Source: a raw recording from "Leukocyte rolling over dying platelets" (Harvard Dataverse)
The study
Leukocytes are perfused through flow chambers over surface-bound platelets, dying or healthy, at several shear rates, to assess binding kinetics and interaction strength.

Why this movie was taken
It is recording 3 of 8 made in sequence in one 300 µm wide channel (100, 100, 300, 300, 300, 600, 1800, 1800 per second), starting 8 min after the first; here shear is 300 per second. 'Spread' in the file name is inferred to mean spread platelets, probably the healthy condition (not stated). Notes list 100 µg/ml fibrinogen, presumably the coating. Species, leukocyte subtype and platelet treatment are unknown. Single-panel DIC transmitted light, no fluorescent marker: large round cells are leukocytes and small bodies on the surface are platelets (inferred from size). Flow runs bottom to top (inferred). 40x objective, 0.324 µm per pixel, field 218 x 166 µm; 85 frames over 83.4 s, 1 s apart (first interval 0.5 s). Exposure is 80 ms, so free-flowing cells may appear as streaks. Time of flow onset is unknown. The brighter first frame, whole-field brightness shifts and clipped highlights are acquisition artefacts. All frames are kept, downscaled, at one fixed contrast.

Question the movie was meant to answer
How, if at all, do perfused leukocytes interact with the platelet-covered surface at this shear rate?

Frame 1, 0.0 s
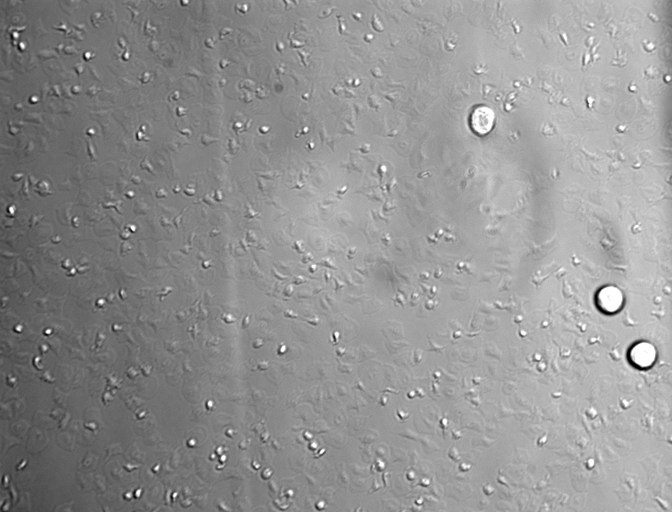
The system is a reconstructed meeting of leukocytes with a platelet-coated surface, as at an injured vessel wall. Platelets bind fibrinogen, presumably the coating here, through integrin αIIbβ3, then flatten and extend lamellae. In other work, activated platelets display P-selectin, whose fast bonds with leukocyte PSGL-1 slow flowing cells into rolling. Chemokine or other activation can then engage the leukocyte integrin Mac-1, which binds GPIbα or platelet-bound fibrinogen and arrests the cell. The experiment asks whether bonds form quickly enough, and hold strongly enough, against drag at 300 per second.

The platelets already form a dense but incomplete carpet: many are thin, irregular or pointed, consistent with spreading, while others remain compact and refractile. Three leukocytes, about 9 µm across, sit among them, and the uppermost is slightly oval with a textured interior. A free cell near the wall should travel at roughly 1 mm/s and smear over tens of micrometres during the exposure, so these sharp outlines imply that the cells are being held or strongly slowed. One frame cannot separate rolling from firm arrest, nor show whether platelets or exposed fibrinogen provide the hold. A long, narrow streak along the flow, far from the three cells, is probably an unbound cell passing. The broad blur around the uppermost leukocyte is not streaked in this way, so it is something slow or fixed out of focus, and it may contribute to that cell's coarser look.

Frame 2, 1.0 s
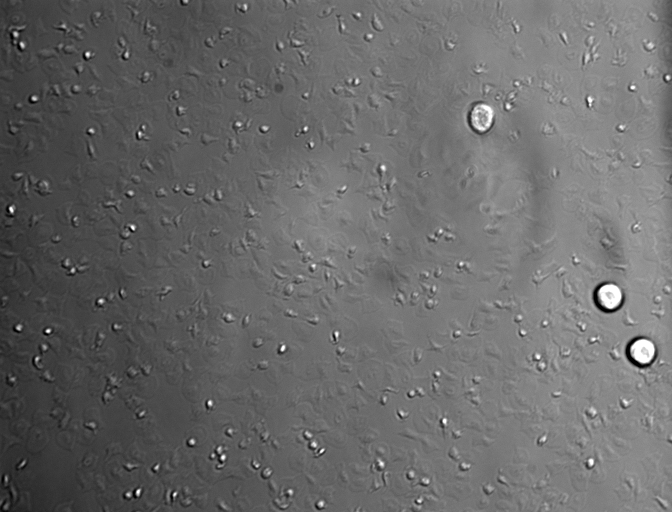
All three leukocytes are creeping along the platelet-covered surface rather than sitting firmly arrested. Each advances about 0.5-1 µm in the inferred flow direction, while the platelets keep their positions, so the whole field has not simply drifted. If this first interval was really 0.5 s, that is about 1-2 µm/s, several hundred times slower than an unbound cell near the wall. Such slow travel fits rolling: drag peels bonds at the rear while new ones form at the front, probably P-selectin with PSGL-1, although integrin bonds to platelets or exposed fibrinogen could contribute. Rotation is not yet demonstrated, because the interior texture newly visible in two cells comes from reduced highlight clipping, so sliding remains possible.

The broad blur beside the uppermost cell is still there, so it is not a cell travelling free in the stream, which would have crossed the field. Whether it is fixed or drifting slowly cannot be judged over so short a step. The platelets show no clear change in shape and withstand this shear.

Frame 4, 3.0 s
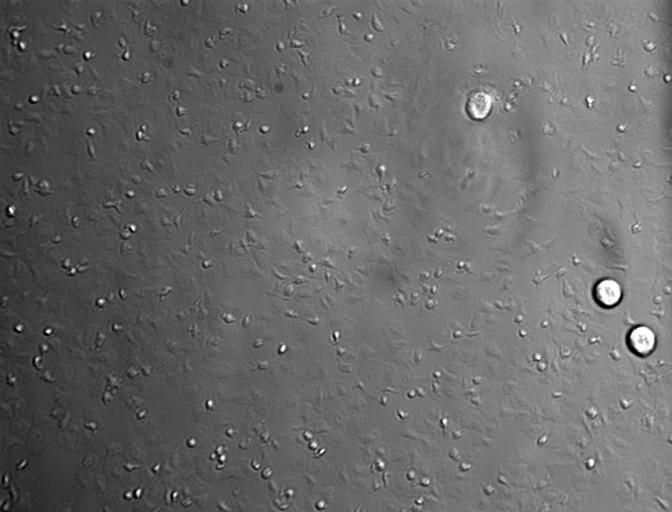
The leukocytes continue to roll or creep slowly, and they now clearly differ in how strongly the surface holds them. Over 2 s, the uppermost cell advances about 4 µm and the lowest about 3.5 µm, but the middle one only a little over 1 µm, or roughly 0.6 µm/s. The cells are similar in size and should feel comparable drag, so the middle cell probably has more or longer-lived bonds, through local platelet ligand or its own receptors. The lowest cell covers more ground in the first second than in the second, as expected when few bonds form and break at random, although the difference is small.

A 9 µm cell rolling 4 µm without slipping would turn about 50°. The interiors of the faster cells do change, and the uppermost cell's oval outline tilts, which favours rolling, but no mark can be followed around a cell. No leukocyte arrests or detaches, and the platelets beneath stay anchored.

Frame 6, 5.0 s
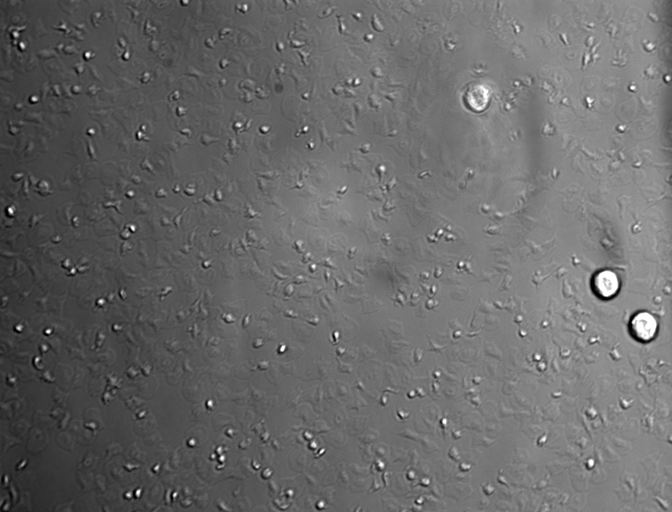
All three leukocytes keep rolling or creeping, but their ranking has changed, which points to a fluctuating hold rather than fixed differences between cells. The middle cell speeds up to about 1.6 µm/s, more than double its earlier pace, while the uppermost slows from about 2 to roughly 1.3 µm/s, and the lowest is now fastest at about 2.3 µm/s. This weakens my earlier suggestion that the middle cell is simply better bonded: drag should be nearly constant, so the bonds under each cell probably vary as it passes over new platelets and gaps.

The uppermost cell's oval outline has become rounder and the texture inside all three has rearranged, as expected if slightly irregular cells turn; the lowest would rotate about 60° without slip. Active shape change could contribute, and rotation is still not directly traced. The leukocytes neither spread nor stop, so nothing yet suggests integrin-mediated firm arrest, and the platelets stay anchored.

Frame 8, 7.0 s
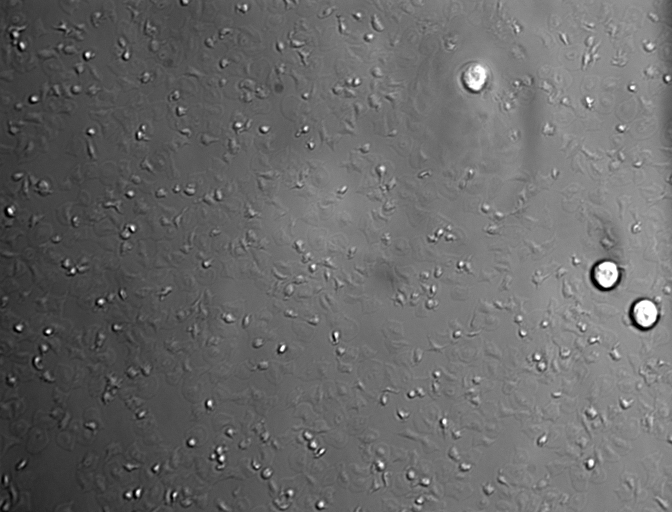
The leukocytes are still rolling or creeping, and the uppermost now shows the uneven, stepwise travel expected when a few bonds carry the load. It moves about 2 µm in the first second and a little over 4 µm in the next, its fastest step so far. Midway its trailing side looks tapered, and it becomes rounder again as it lurches onto a small platelet directly ahead. One explanation is that rear bonds stretched the cell and then failed before new ones caught it, but an irregular cell turning in the flow would look similar. Its rim also darkens, but a broad out-of-focus body is drifting past it downstream at about 3 µm/s and blurs the platelets there too, so a change in the cell's height cannot be inferred.

The middle cell keeps a steady 1.5 µm/s, and the lowest slows from roughly 2.5 to 1.6 µm/s. Over these two steps the three cells change speed independently, which favours local variation in bonds over a shared flow pulse. No cell stops, spreads or detaches, and the platelets hold.

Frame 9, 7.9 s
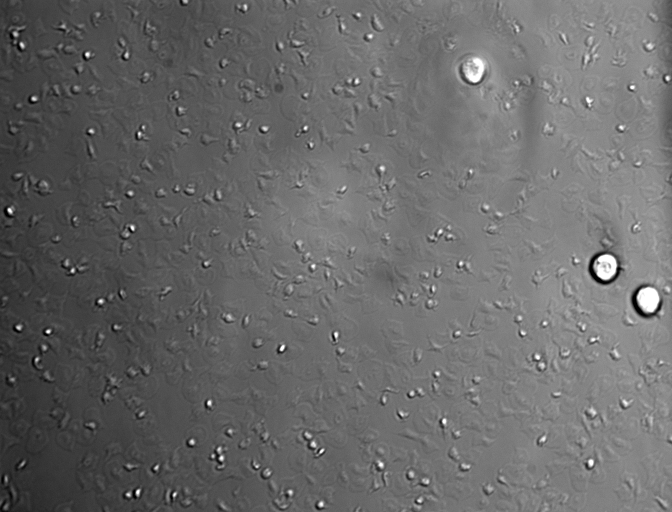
The leukocytes keep rolling or creeping, and the surge has now passed to a different cell, again as expected when each is held by its own small, changing set of bonds. The lowest advances about 4 µm in roughly a second, more than twice its last step, while the uppermost falls from just over 4 to about 2.5 µm and the middle one quickens to a similar pace.

The lowest cell also veers nearly 1 µm sideways, toward and apparently over a small platelet just ahead. Bonds catching off-centre could pivot it, though contact with uneven platelets could deflect it without adhesion. Its interior texture changes markedly, compatible with rotation of about 50° without slip, but clipped highlights keep this unproven.

A small point beside the middle cell stays put as the cell moves past, so it is probably a surface platelet rather than a membrane tether. Platelets remain anchored, and no leukocyte arrests or detaches.

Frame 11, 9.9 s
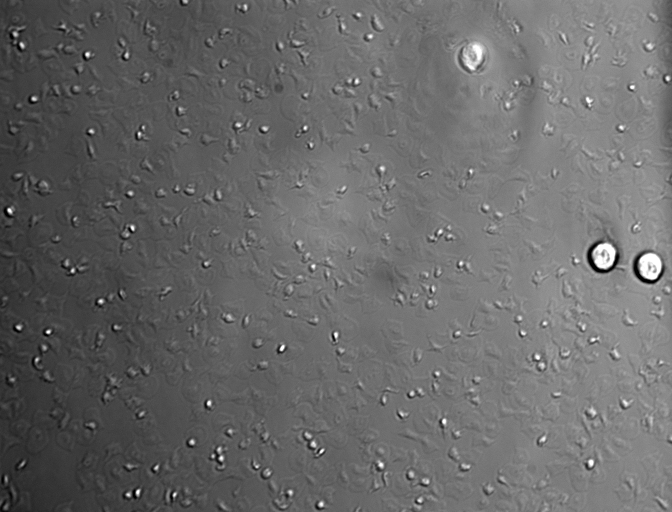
The lowest leukocyte partly loses its grip and is quickly caught again, the clearest sign yet that only a few bonds restrain it. It travels about 7.5 µm in the first second, then only about 3 µm in the next. A free cell would cover 7.5 µm in roughly 10 ms, so even this surge was mostly restrained. It could contain a brief release and recapture, or several rapid slips, that one frame per second cannot separate. Small platelets it had covered or crowded reappear behind it, still anchored.

The middle cell, now almost alongside and so in nearly the same flow, instead slows from about 2.2 to 1.3 µm/s as it moves onto a small platelet. Fresh platelet bonds could be braking it, though a physical bump might too. The uppermost cell drops to about 1 µm/s and then recovers to roughly 3, so its near-stop is not durable arrest. The fixed point beside the middle cell again stays put, supporting a surface origin.

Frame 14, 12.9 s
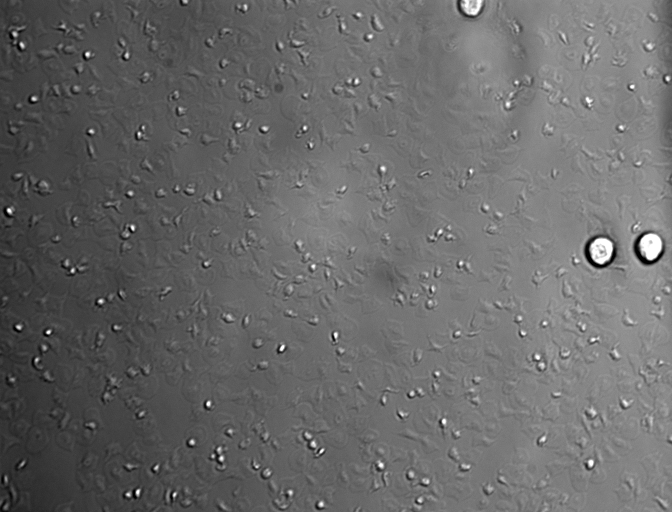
Control of the rolling has shifted again: the uppermost leukocyte breaks from a near-stall into a sustained surge, while the middle one is held tighter than before. The uppermost advances only about 1 µm in the first second, then roughly 8 µm in each of the next two, and is now leaving the field. As it speeds up, it uncovers a small, ring-like body, probably a platelet it had been sitting on. This fits rear bonds to that platelet failing with few replacements ahead, though a mechanical obstacle could also have held it. Even 8 µm/s remains far below free flow.

The middle cell creeps at only about 0.6 µm/s. The lowest slows to about 1 µm/s, then steps nearly 4 µm and overtakes it, so neighbours under similar drag again behave independently. The fine strand between them stays fixed, suggesting a platelet process rather than a cell-borne tether. Neither cell visibly spreads, and the platelets remain anchored.

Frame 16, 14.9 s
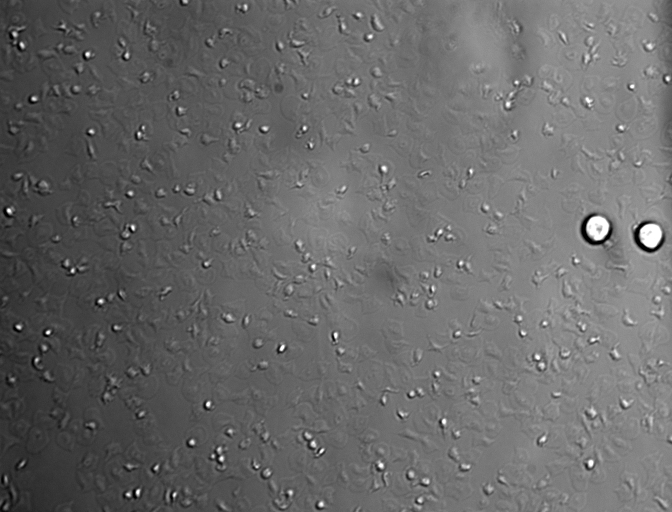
The tightly held middle leukocyte breaks free of its stall and is then caught again, while the uppermost slows before being carried out of view. The middle cell had been creeping at about 0.6 µm/s. It now jumps roughly 6.5 µm forward and 1 µm sideways in one second, retaking the lead, then advances only about 1 µm. Its departure exposes a small body, probably a platelet it had been sitting on, and the body stays behind. As with the uppermost cell earlier, this suggests bonds to that platelet gave way and new ones caught the cell farther on, although it could have been snagged mechanically.

The lowest cell slows from about 3 to 1 µm/s, its outline rounding, as it draws alongside another small platelet that may be braking it. The uppermost cell drops from 8 to about 2.5 µm/s before exiting, so its surge was also restrained. The two slow cells are not proven arrested, and the platelets remain anchored.

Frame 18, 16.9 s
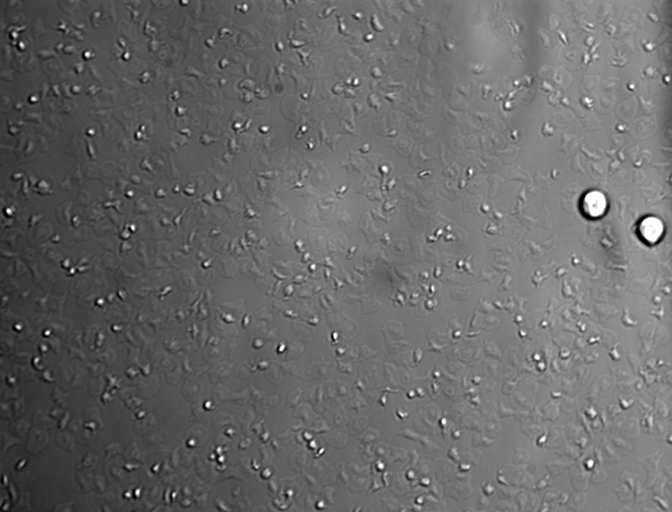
The two leukocytes still in view have fallen into opposite states: the middle one rolls steadily, while the lowest is held back and appears to stretch against its rear attachment. The middle cell covers about 4 µm in each second and opens its lead to about 8 µm. It continues to veer slightly sideways, and its interior texture rearranges, as expected for turning about 50° per second. The body it left behind now shows an angular, pointed outline and stays fixed, supporting a partly spread platelet.

The lowest cell creeps at only about 1 µm/s past the small platelet at its flank, and its upstream edge sharpens from rounded to pointed over both seconds. Drag pulling a soft cell away from a few rear bonds, perhaps through a short membrane tether, would produce this teardrop; an active rear protrusion or an irregular cell turning could look similar. No tether strand is resolved. Because the cell still advances, this is strong braking rather than firm arrest, and the platelets remain anchored.

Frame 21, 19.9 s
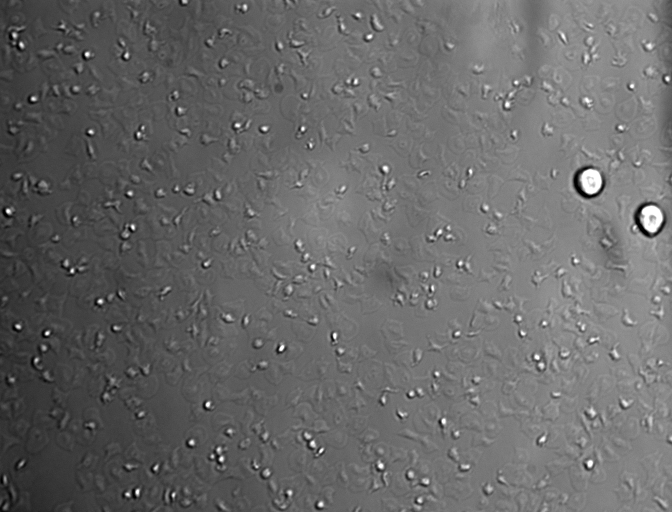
The leukocytes remain in slow, bond-limited rolling or creeping, with the middle one now losing speed and the lowest still strongly braked and stretched. The middle cell's steps shorten from about 3 to just over 2 and then 2 µm per second while its interior texture rearranges. This gradual slowing differs from its earlier jump and catch, and would fit bonds accumulating beneath it, perhaps on the thinly spread platelets here, though no particular platelet can be credited.

The lowest cell advances only 3-4 µm in 3 s, leaving behind the small fixed platelet at its flank. Its upstream end stays pointed throughout and travels forward with the cell, which weakens my idea of a short, fixed rear anchor. Rolling this far without slip would turn the cell about 40° and carry a fixed bump away from the rear, so a taper that keeps re-forming there fits renewed rear bonds, a lengthening tether too thin to resolve, or a uropod-like active rear better than a rigid irregular cell turning. Neither cell arrests or visibly spreads.

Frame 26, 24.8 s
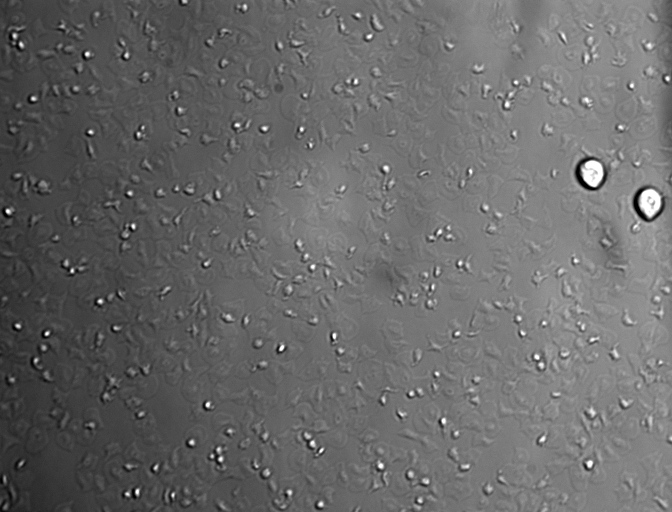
Both remaining leukocytes are slowing further, and the middle one is close to stalling. Its steps shrink from about 0.7-0.8 µm per second to roughly 0.2, while the lowest falls from about 1.4 to 0.5 µm/s. Bonds may be accumulating beneath both cells, possibly including integrin bonds to spread platelets or exposed fibrinogen. Because they slow together, and quicken and slow in the same seconds late in the interval, a modest change in flow cannot be excluded.

The lowest cell keeps its pointed rear for the whole interval while creeping about 5 µm; the middle cell's rear tapers too as it nears its stall. The point on the lowest cell has now persisted for about 9 s and 9 µm of travel, which would turn a non-slipping cell more than 100°, so a fixed bump on a tumbling cell fits poorly. Drag against rear bonds that keep renewing, or a uropod-like active rear, seems more likely. The middle cell's interior pattern also changes little late on, as expected with minimal rotation. Neither cell visibly spreads, and near-stalls have reversed before, so firm arrest remains unproven.

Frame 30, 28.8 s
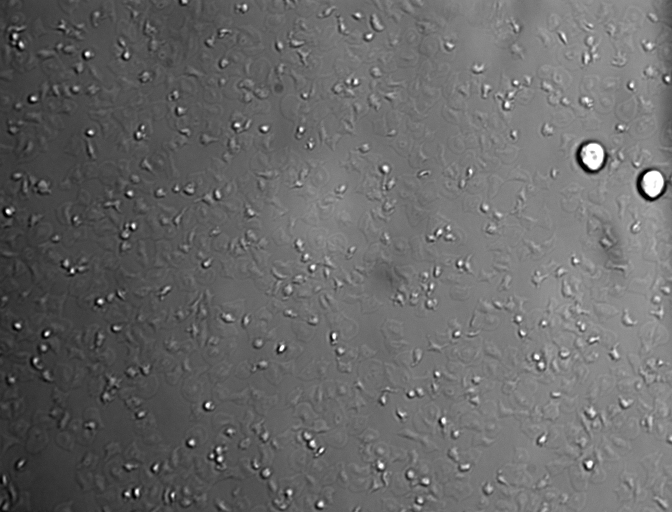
Both leukocytes recover from their near-stalls and resume rolling or creeping, so the slowing did not mature into firm arrest; any extra bonds formed beneath them were reversible. The middle cell still moves only about 0.5 µm in the first second, then advances nearly 2 µm in each of the next two and about 1.2 µm in the last, passing onto fine platelet processes ahead. The lowest covers about 1.5 and then 1 µm, before rising to nearly 2 µm/s and drifting about 1 µm sideways. Because they speed up at different times, separate bond failures probably contribute, though a small shared flow change remains possible.

The lowest cell's pointed rear rounds up as its pace rises. Elastic recoil as rear bonds let go would do this. Its 6 µm of travel would also turn a non-slipping cell about 80°, but the point had already outlasted more travel than that while the cell was slow, so recoil is the better explanation, without excluding turning. The platelet behind it stays anchored, and neither leukocyte spreads.

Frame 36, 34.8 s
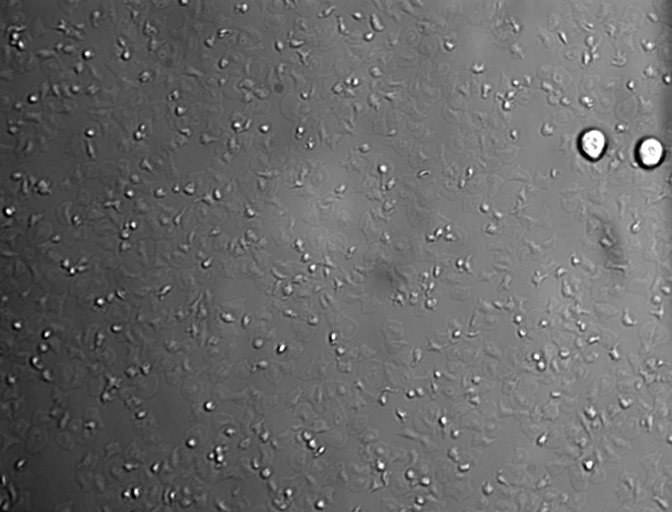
The two leukocytes diverge again: the lowest is braked beside a small platelet and then breaks past it, while the middle one sinks back toward a stall. The lowest slows from about 2 to 0.9-1.3 µm/s as it draws alongside that platelet. It then jumps nearly 4 µm in the last second, leaving the platelet anchored at its trailing flank. Bonds to this platelet probably held it and then failed, although a mechanical catch could look the same. Its tapered rear rounds up with the jump, fitting elastic recoil, but the jump would also turn a non-slipping cell about 50°.

The middle cell falls from about 0.9 to 0.4 µm/s, with a slight late recovery to 0.7. Its pointed rear develops and persists for several seconds, as expected from continually renewed rear bonds or a uropod-like rear. Its lead shrinks from 9 to 3 µm, so the cells are clearly held to different degrees. Both do quicken in the same last second, however, so a small shared push could have triggered the jump in the less firmly held cell. Neither cell firmly arrests or spreads.

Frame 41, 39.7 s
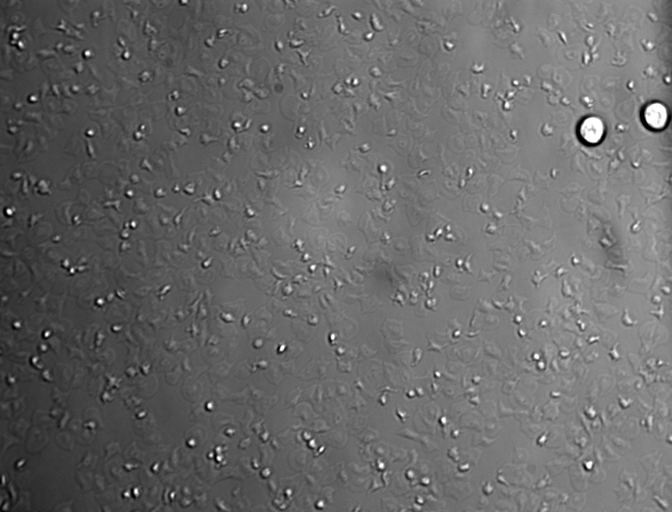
Bond-limited rolling or creeping continues, with the two leukocytes trading places: the lowest escapes its brake in bursts and overtakes the middle one. The lowest steps roughly 2, 3, 2 and then 4 µm in successive seconds before dropping to about 1 µm, turning a 3 µm deficit into a lead of 4-5 µm. The platelet that braked it stays anchored well behind. Its stops and starts could reflect a few bonds failing and re-forming, but the middle cell, at a third to a half of the pace, speeds up and slows in the same seconds. A shared pulse in the flow may therefore set the beat, while the number of bonds sets how far each cell slips. The lowest cell's final catch occurs near another small platelet and its fine process, but contact alone does not show which ligand holds it.

The middle cell averages only about 0.9 µm/s. Its pointed rear persists for three seconds, then rounds up as it quickens to about 1.5 µm/s and its interior pattern rearranges. Release of rear bonds with elastic recoil would produce this, although turning or retraction of a uropod-like rear remains possible. Its renewed advance shows that this second near-stall was also reversible, so neither cell has firmly arrested or spread.

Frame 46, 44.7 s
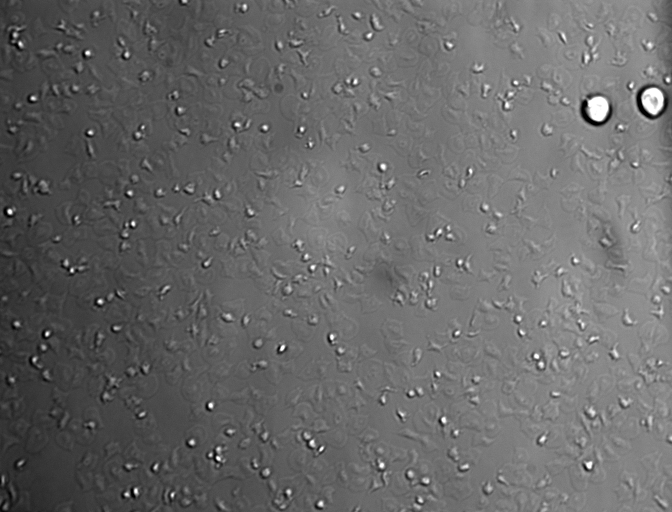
The middle leukocyte makes one more bond-release jump and is then braked again, just as it reaches a small platelet cluster. It advances about 4 µm in the first second, then slows through 1 and 0.7 to only 0.2 µm per second, recovering to about 1 µm/s at the end. New bonds to those platelets probably caught it. However, it also veers nearly 2 µm away from the cluster as it draws alongside, and its outline meets the platelets at that flank, so physical obstruction could be slowing and deflecting it too.

The lowest cell stays strongly braked at about 0.5-1.5 µm/s, so its lead shrinks from nearly 5 to about 3 µm. Its upstream end tapers again as it creeps, fitting drag against renewing rear bonds or a uropod-like rear. Both cells take their longest step in the first second and both quicken again in the last, so a small shared flow change is possible, but the middle cell's much larger jump still requires a weaker hold under that cell. Neither cell firmly arrests or visibly spreads, and the surrounding platelets remain anchored.

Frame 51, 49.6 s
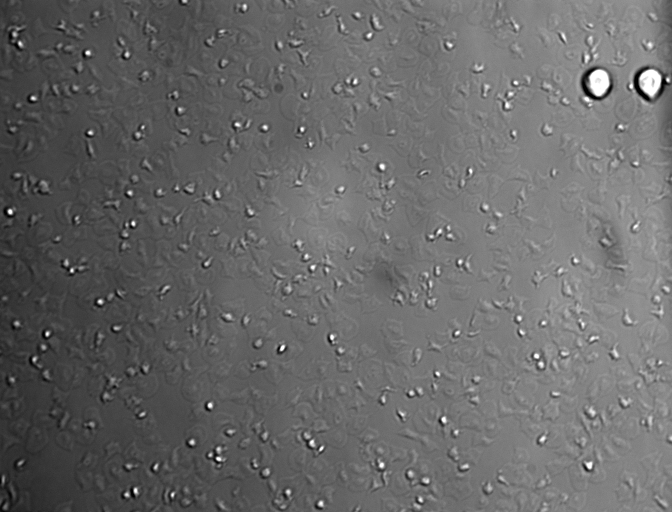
The middle leukocyte works free of the platelets that were slowing it and draws level with the lowest cell, which stays braked with a stretched rear. The middle cell quickens from about 1 to nearly 2 and then roughly 2.5 µm/s, before falling back to about 1 µm/s. As it moves off, it uncovers a small platelet at its trailing flank, the one its outline met earlier, still attached. Bonds to that platelet probably peeled away over several seconds, rather than all at once as in its earlier jumps, although sliding past a physical obstacle would look similar.

The lowest cell twice speeds up to 1.5-1.7 µm/s and falls back to about 1. Its pointed rear persists while it advances nearly 6 µm, enough to turn a non-slipping cell about 75°. That again favours renewing rear bonds or a uropod-like rear over simple tumbling. The two cells quicken and slow in the same seconds throughout, so a small pulsation in the flow probably drives part of the rhythm, while the different step sizes reflect how strongly each is held. Neither firmly arrests or spreads.

